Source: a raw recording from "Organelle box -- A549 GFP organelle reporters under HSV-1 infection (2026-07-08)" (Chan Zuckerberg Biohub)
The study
Live A549 human lung adenocarcinoma cells, each well carrying one GFP-tagged organelle marker, were left uninfected or given mCherry-tagged herpes simplex virus 1 (HSV-1) at MOI 3, and imaged on a spinning-disk confocal.

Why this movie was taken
It is one of 14 uninfected control fields for this marker (wells A5, D5), filmed for comparison with 21 infected fields (wells B5, C5). It was not chosen for what it shows and may be uneventful. Four panels show one field: top left, GFP-tagged ATP1B3, a plasma membrane marker (maximum projection, which may not span the cells' whole depth); top right, label-free phase; bottom left, the virus's mCherry channel, though no virus was added here; bottom right, Hoechst (DNA). The last three are single planes. There are 7 frames, at 0, 3, 6, 9, 12, 15 and 18 h after virus was added to the infected wells; 0.351 µm per pixel. Cells can move, divide or detach unseen between frames. Fluorescence is shown with gamma 0.7 and fixed contrast; the brightest parts can saturate. Bleaching, drift and focus are uncorrected. Fields of one well may overlap and are not independent replicates.

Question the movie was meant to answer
Without virus, what happens, if anything, to the membrane marker, cell shape, cell number and nuclei over 18 h?

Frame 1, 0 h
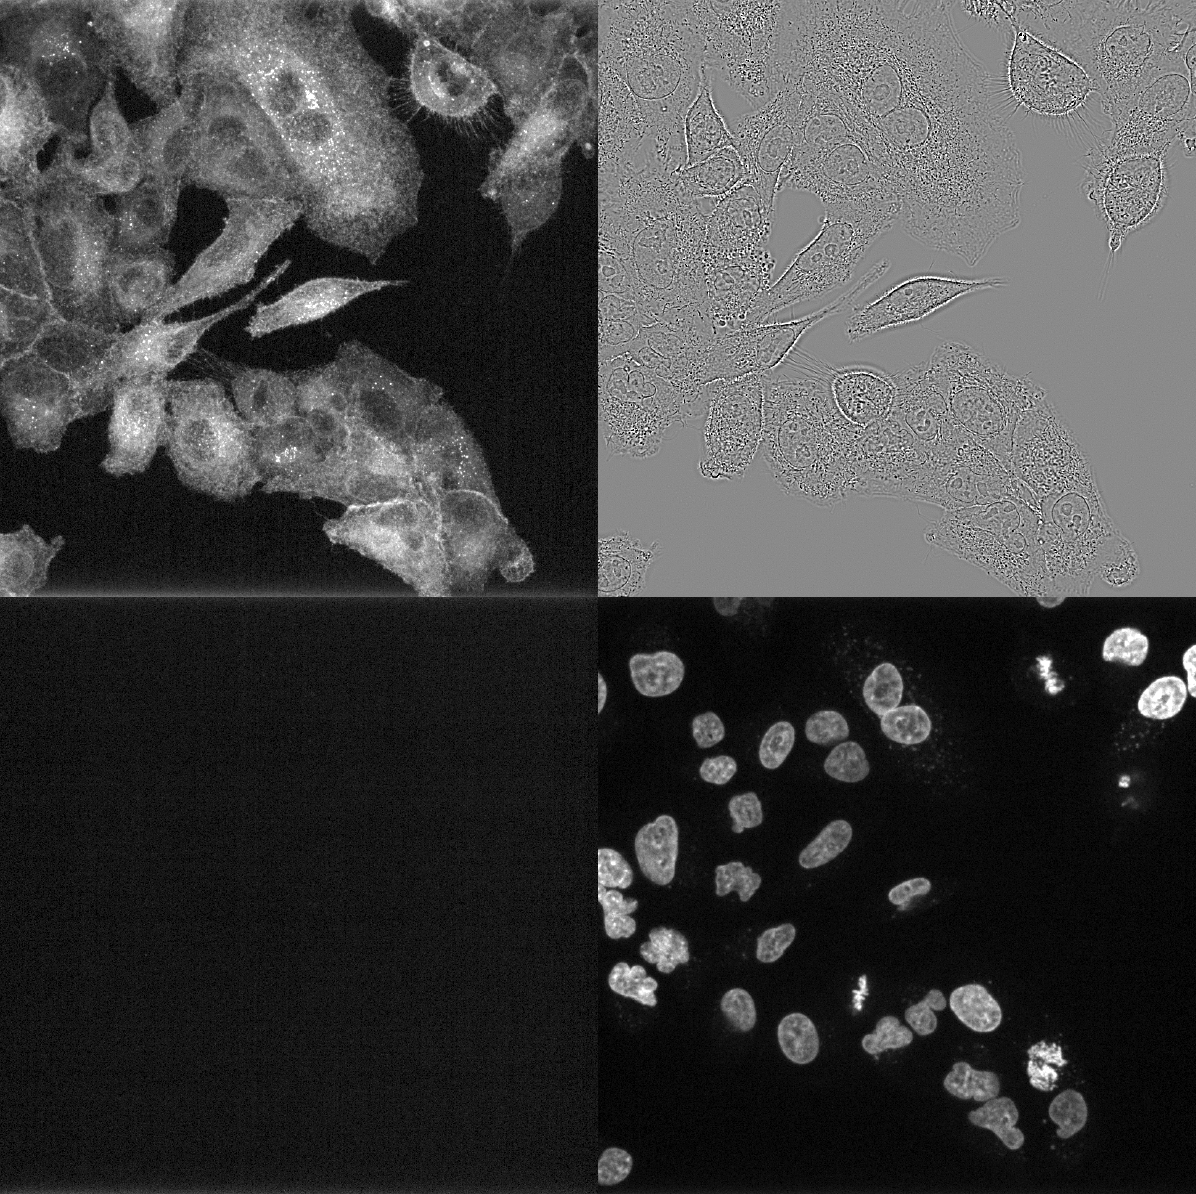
These A549 lung adenocarcinoma cells carry GFP on ATP1B3, the β3 subunit of the Na⁺/K⁺-ATPase. In other work, β subunits pair with the catalytic α subunit in the ER and help bring the pump to the surface, where it exports three Na⁺ for two K⁺ per ATP, sustaining ion gradients and cell volume (PMC8192048). The infected wells ask whether HSV-1 alters this membrane; this field shows what growth, migration and 18 h of imaging do without it.

At 0 h the population is subconfluent and proliferating. Spread cells form islands around bare substrate, with spindle-shaped cells at the gaps, probably migrating. ATP1B3 covers cell surfaces and sharpens along some contacts, where two membranes meet edge-on, while bright puncta, some clustered near nuclei, are probably endosomal or Golgi cargo. Two rounded cells hold compact chromosome plates, consistent with metaphase; both keep retraction fibres toward open substrate, clearly lined by ATP1B3 on the upper one, which help anchor them. A third cell, in the lower island, has coarsely condensed chromatin but is still flat, probably early mitosis. One compact cell at upper right shows only small bright DNA pieces; its smooth, intact rounded outline and fine retraction fibres favour mitosis with most chromosomes outside this single plane over death. Lobed nuclei and a large, apparently binucleate cell show variation already present without virus. The mCherry channel is empty, as expected.

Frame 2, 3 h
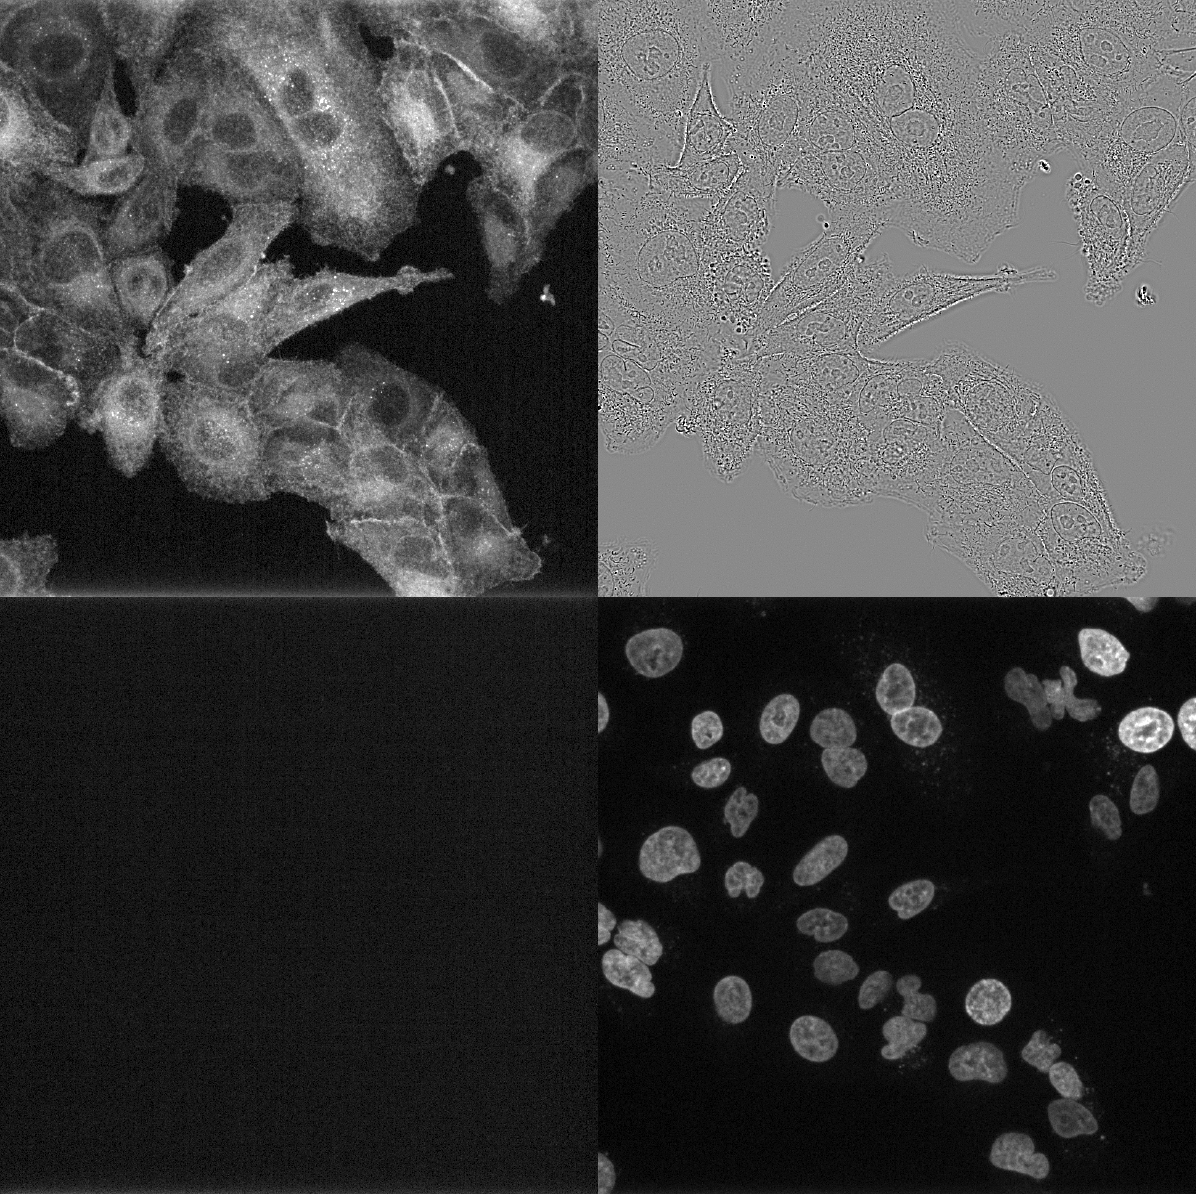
The control population is dividing and respreading. Each of the three mitotic cells seen at 0 h has been replaced by a neighbouring pair of dimmer interphase nuclei, as expected when daughters share the DNA and decondense it. The upper metaphase cell has flattened into a pair separated by a sharp ATP1B3 line, probably their new contact. Retraction fibres would have guided that respreading, as in other cultured cells (PMC7614879). Its daughters' nuclei are strongly lobed, so some of the irregular nuclei noted at 0 h may likewise be shaped during nuclear reassembly after mitosis.

The compact cell at upper right has also given way to two intact nuclei in flattening cells, which supports a fourth division. ATP1B3-positive debris with only a trace of DNA lies on the bare substrate tens of micrometres away, so some other cell may have shed fragments or died; its source is not seen.

The free spindle cell has broadened and joined its neighbours, keeping a long process over bare substrate, and the islands now meet. The mCherry channel remains empty.

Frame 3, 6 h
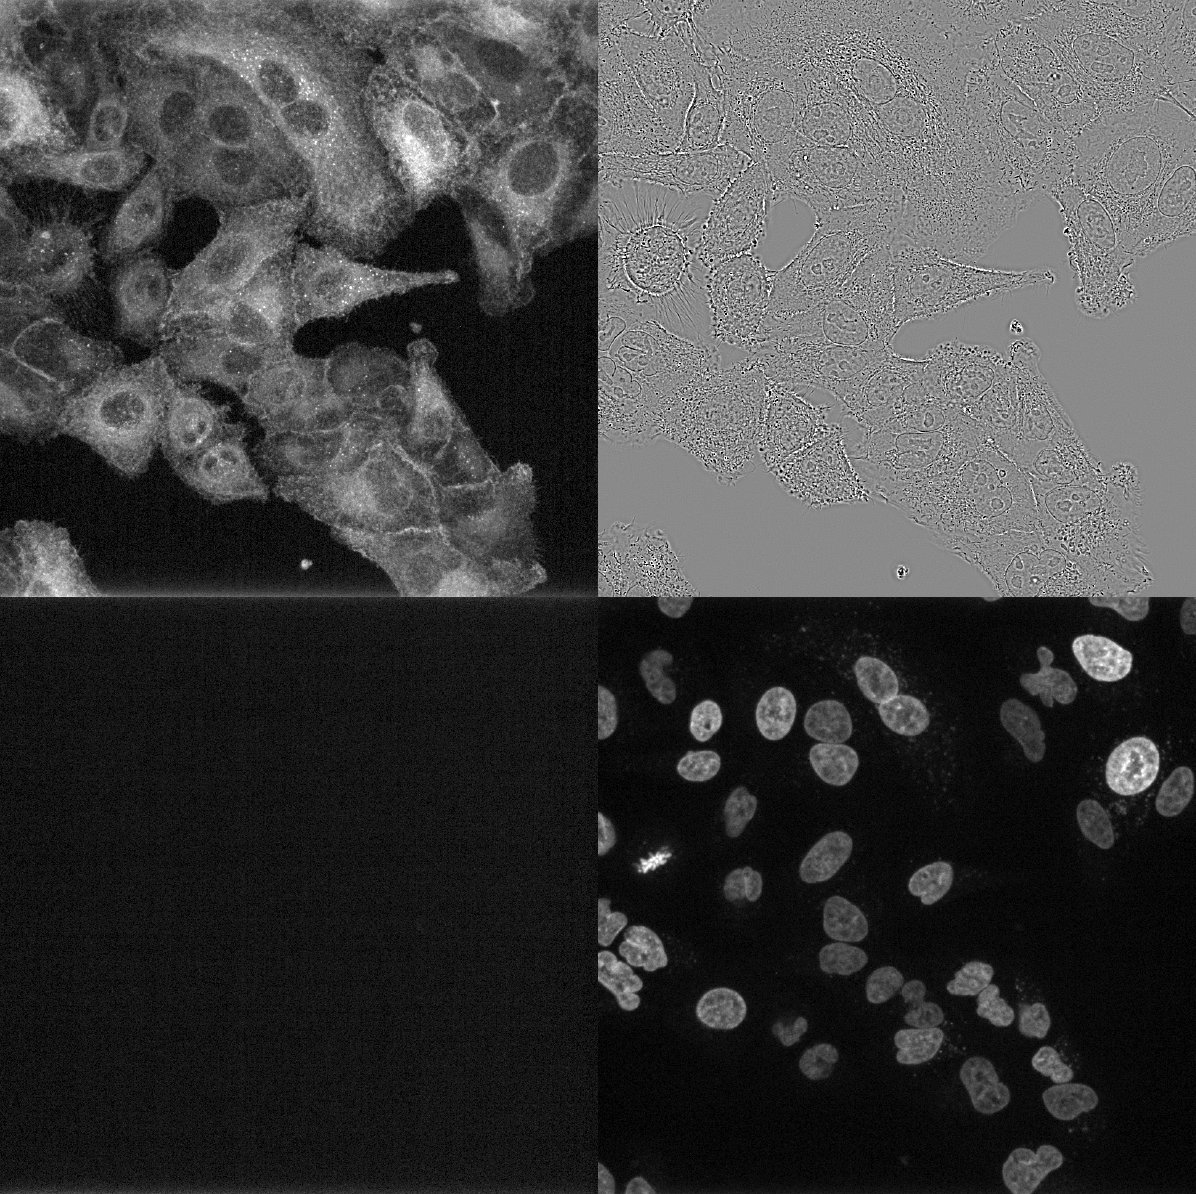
The control cells keep cycling. At the left edge, the flat cell with the large notched nucleus has entered mitosis: its chromosomes now form a compact, ragged plate, consistent with metaphase or nearly so. The cell has rounded up inside a halo of retraction fibres, clearest in phase and faintly lined by ATP1B3. As cortical tension rounds a mitotic cell, these tethers usually preserve its footprint for respreading.

Two single nuclei in the lower island have become pairs, so two cells probably went from interphase through division within 3 h. One pair is still small and compact beside newly exposed substrate, suggesting its daughters have yet to respread fully. The other pair is lobed. Among the upper-right daughters, one nucleus has smoothed to an oval while its sister stays lobed, so post-mitotic irregularity resolves at different rates.

The spindle cell's body has broadened but keeps its process, with ATP1B3 puncta between nucleus and tip, probably vesicles in transit. The mCherry channel stays empty.

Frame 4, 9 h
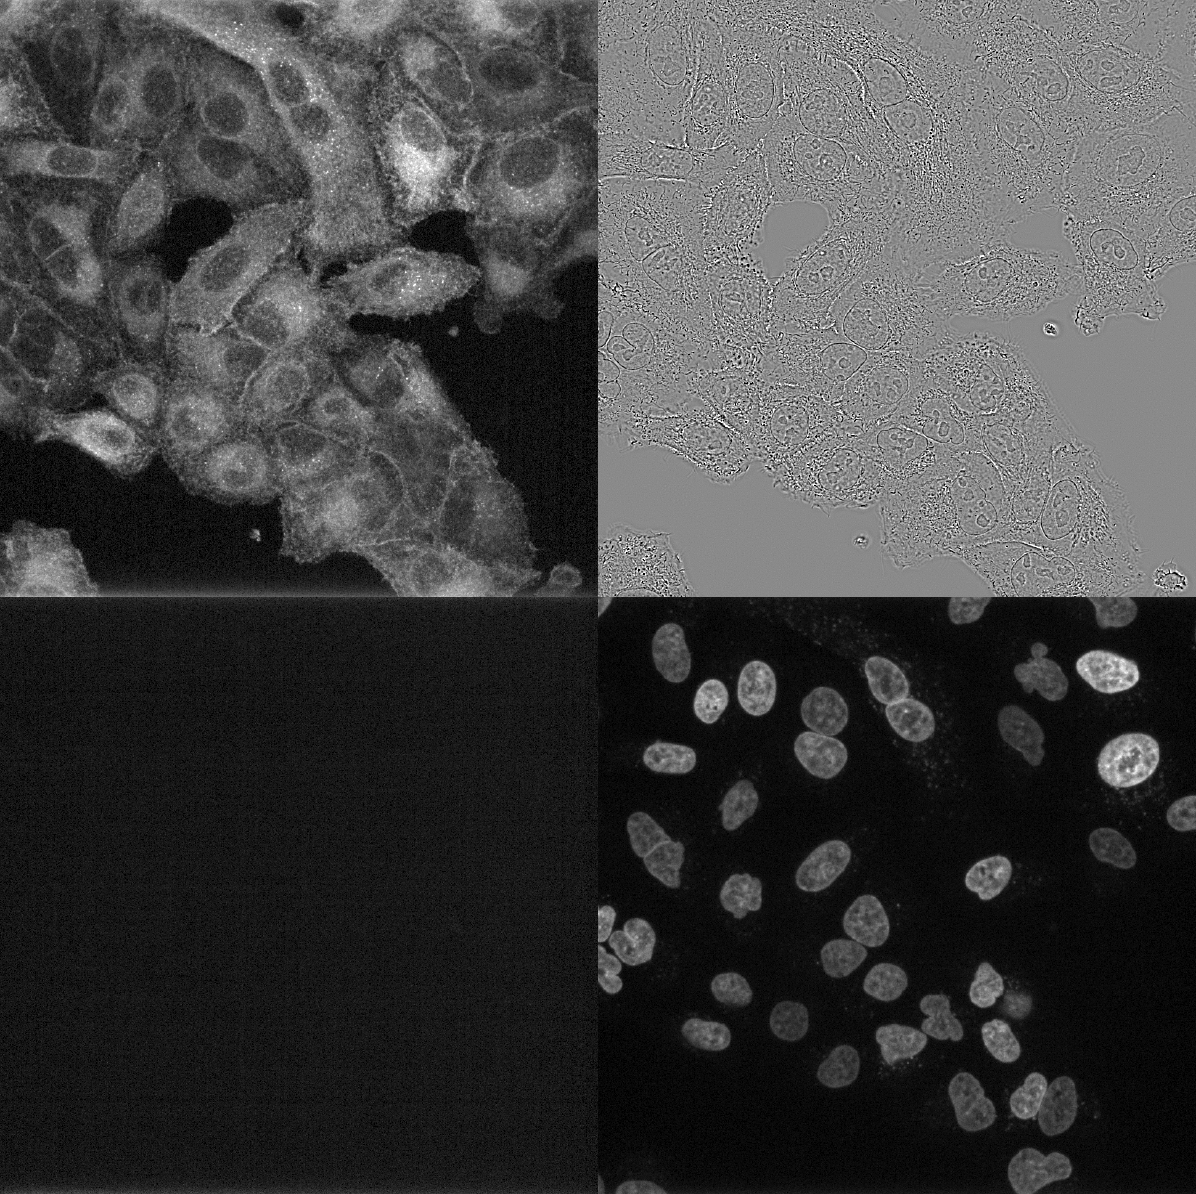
The control cells keep completing mitosis. The metaphase cell at the left edge has divided and respread: two elongated interphase nuclei now abut, with a short ATP1B3 line marking the probable new daughter contact. Its retraction-fibre halo has gone, as expected once spreading cells reoccupy their footprint. At the lower-left margin, a cell with one large round nucleus has given way to two compact cells with smaller nuclei, most likely an unseen division. The outer one's strong ATP1B3 signal probably reflects thicker, less spread membrane in projection, rather than more pump.

The small pair noted at 6 h has broadened, its nuclei have smoothed and the gap to the island has closed, supporting ongoing respreading. An upper-right daughter nucleus remains lobed, so some irregularity persists.

The spindle cell has pulled its body into its former process: its nucleus advanced about 20 µm, its tip only about 7 µm, and a gap opened behind. Its puncta lie mostly ahead of the nucleus, consistent with polarised trafficking. The mCherry channel stays empty.

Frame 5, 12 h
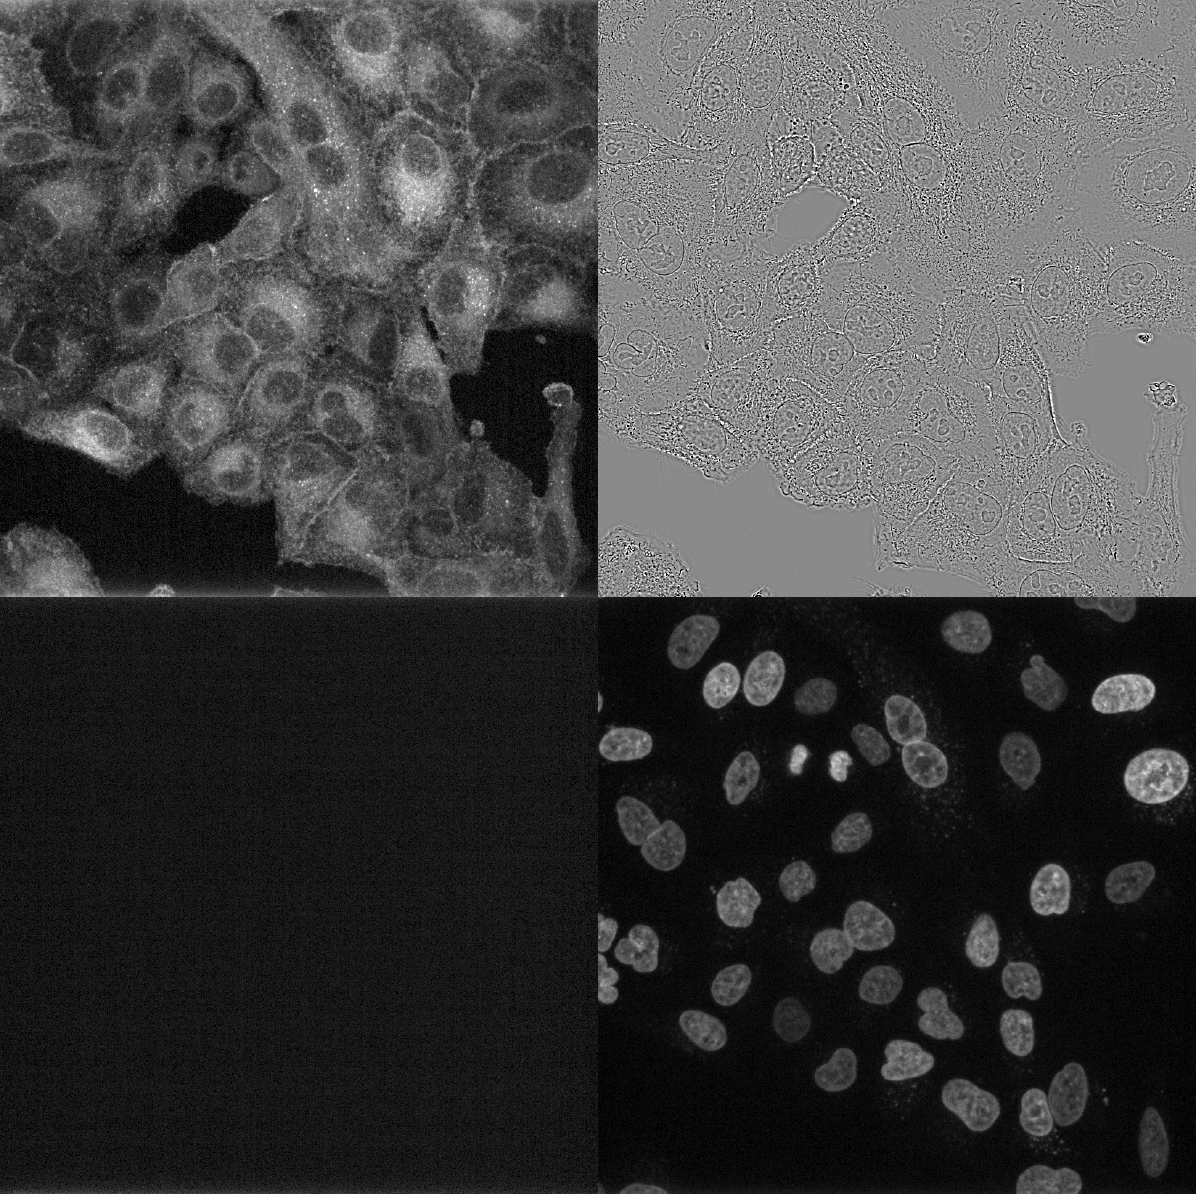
The control cells are dividing and closing gaps. Just above the remaining small gap, two compact, bright chromatin masses about 15 µm apart sit in separate small ATP1B3-outlined cells, consistent with telophase before full decondensation. Two dimmer nuclei nearby suggest that both of the adjacent cells seen there at 9 h divided, one further along, though the divisions themselves fell between frames. Below the gap, one large nucleus has become two smaller ones in adjoining cells, probably another division.

The spindle cell's nucleus has advanced another 22 µm or so, and its body now contacts the upper-right cells, closing the gap there. Its ATP1B3 puncta remain ahead of the nucleus, so its internal membranes still look polarised, but a free process is no longer distinct.

A slender cell has entered at lower right, presumably by migration, with rounded material at its tip, possibly debris it has carried along. Number therefore rises mainly through division, with some immigration. The mCherry channel stays empty.

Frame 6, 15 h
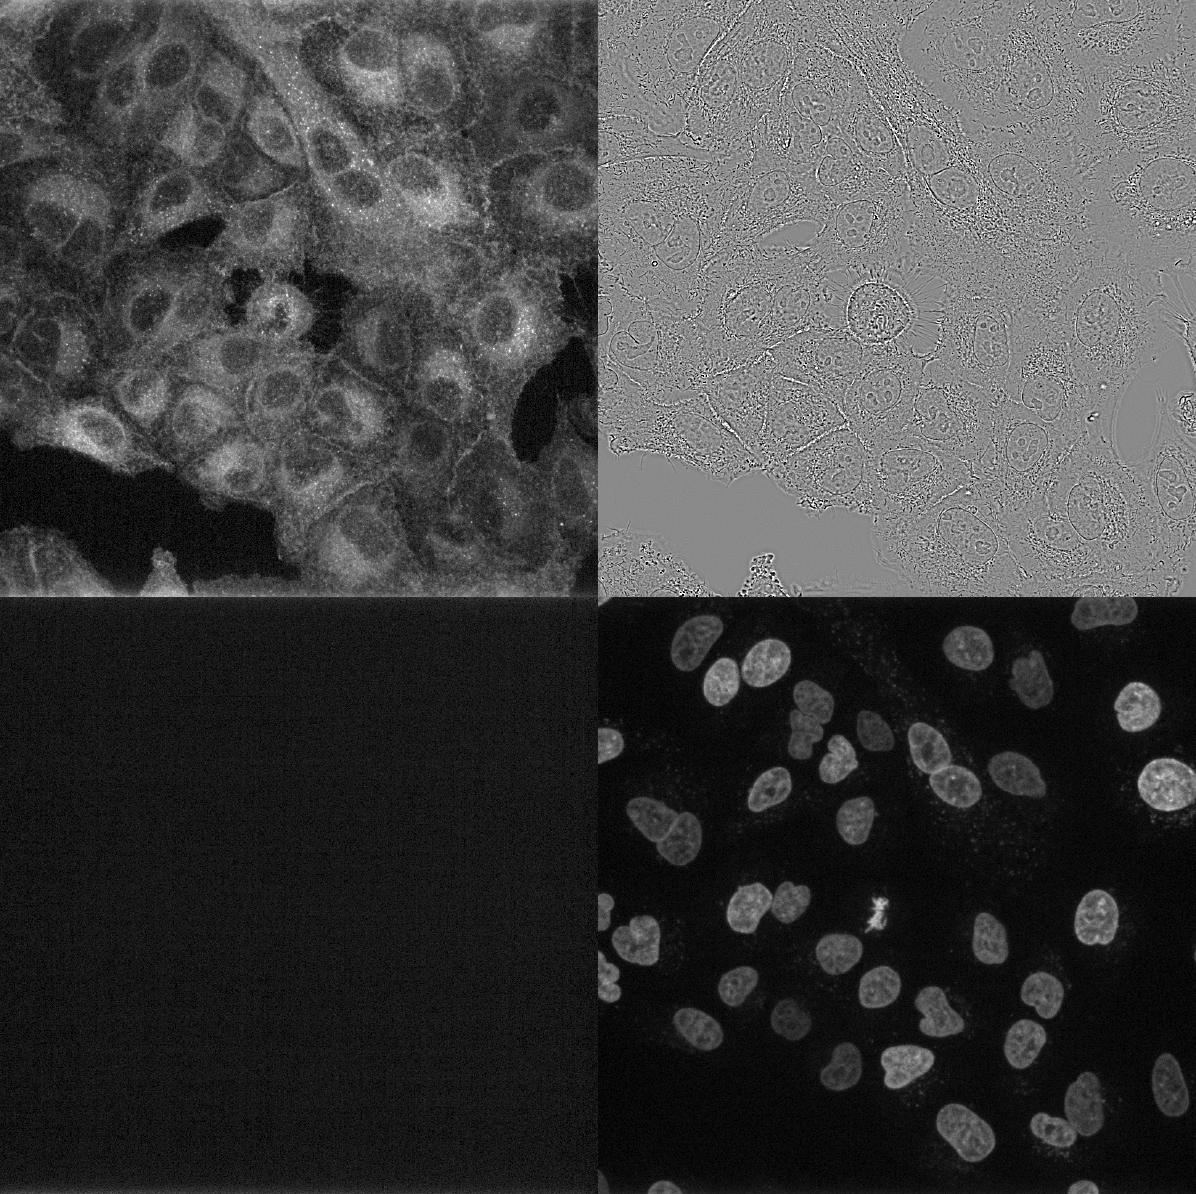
The control layer keeps cycling, and mitotic rounding is reopening space in it. The cell with the large interphase nucleus at the centre of the island now carries a ragged, condensed chromosome plate, consistent with late prometaphase or metaphase. As it rounded, it bared substrate on both sides, spanned by retraction fibres clear in phase. Its ATP1B3 puncta surround a darker centre, probably endomembranes excluded from the spindle and chromosomes.

The telophase pair has decondensed into dimmer, lobed nuclei, strengthening the link between recent division and lobing. The older gap below them has narrowed as neighbours spread.

The former spindle cell's nucleus has advanced about 19 µm with its puncta still ahead, while its body has broadened over bare substrate. The slender immigrant has widened, its nucleus advancing about 20 µm along the gap. One nucleus beyond the spindle cell is no longer in view; fine fibres on exposed substrate there suggest its cell retracted or left the field, though detachment is possible. The mCherry channel stays empty.

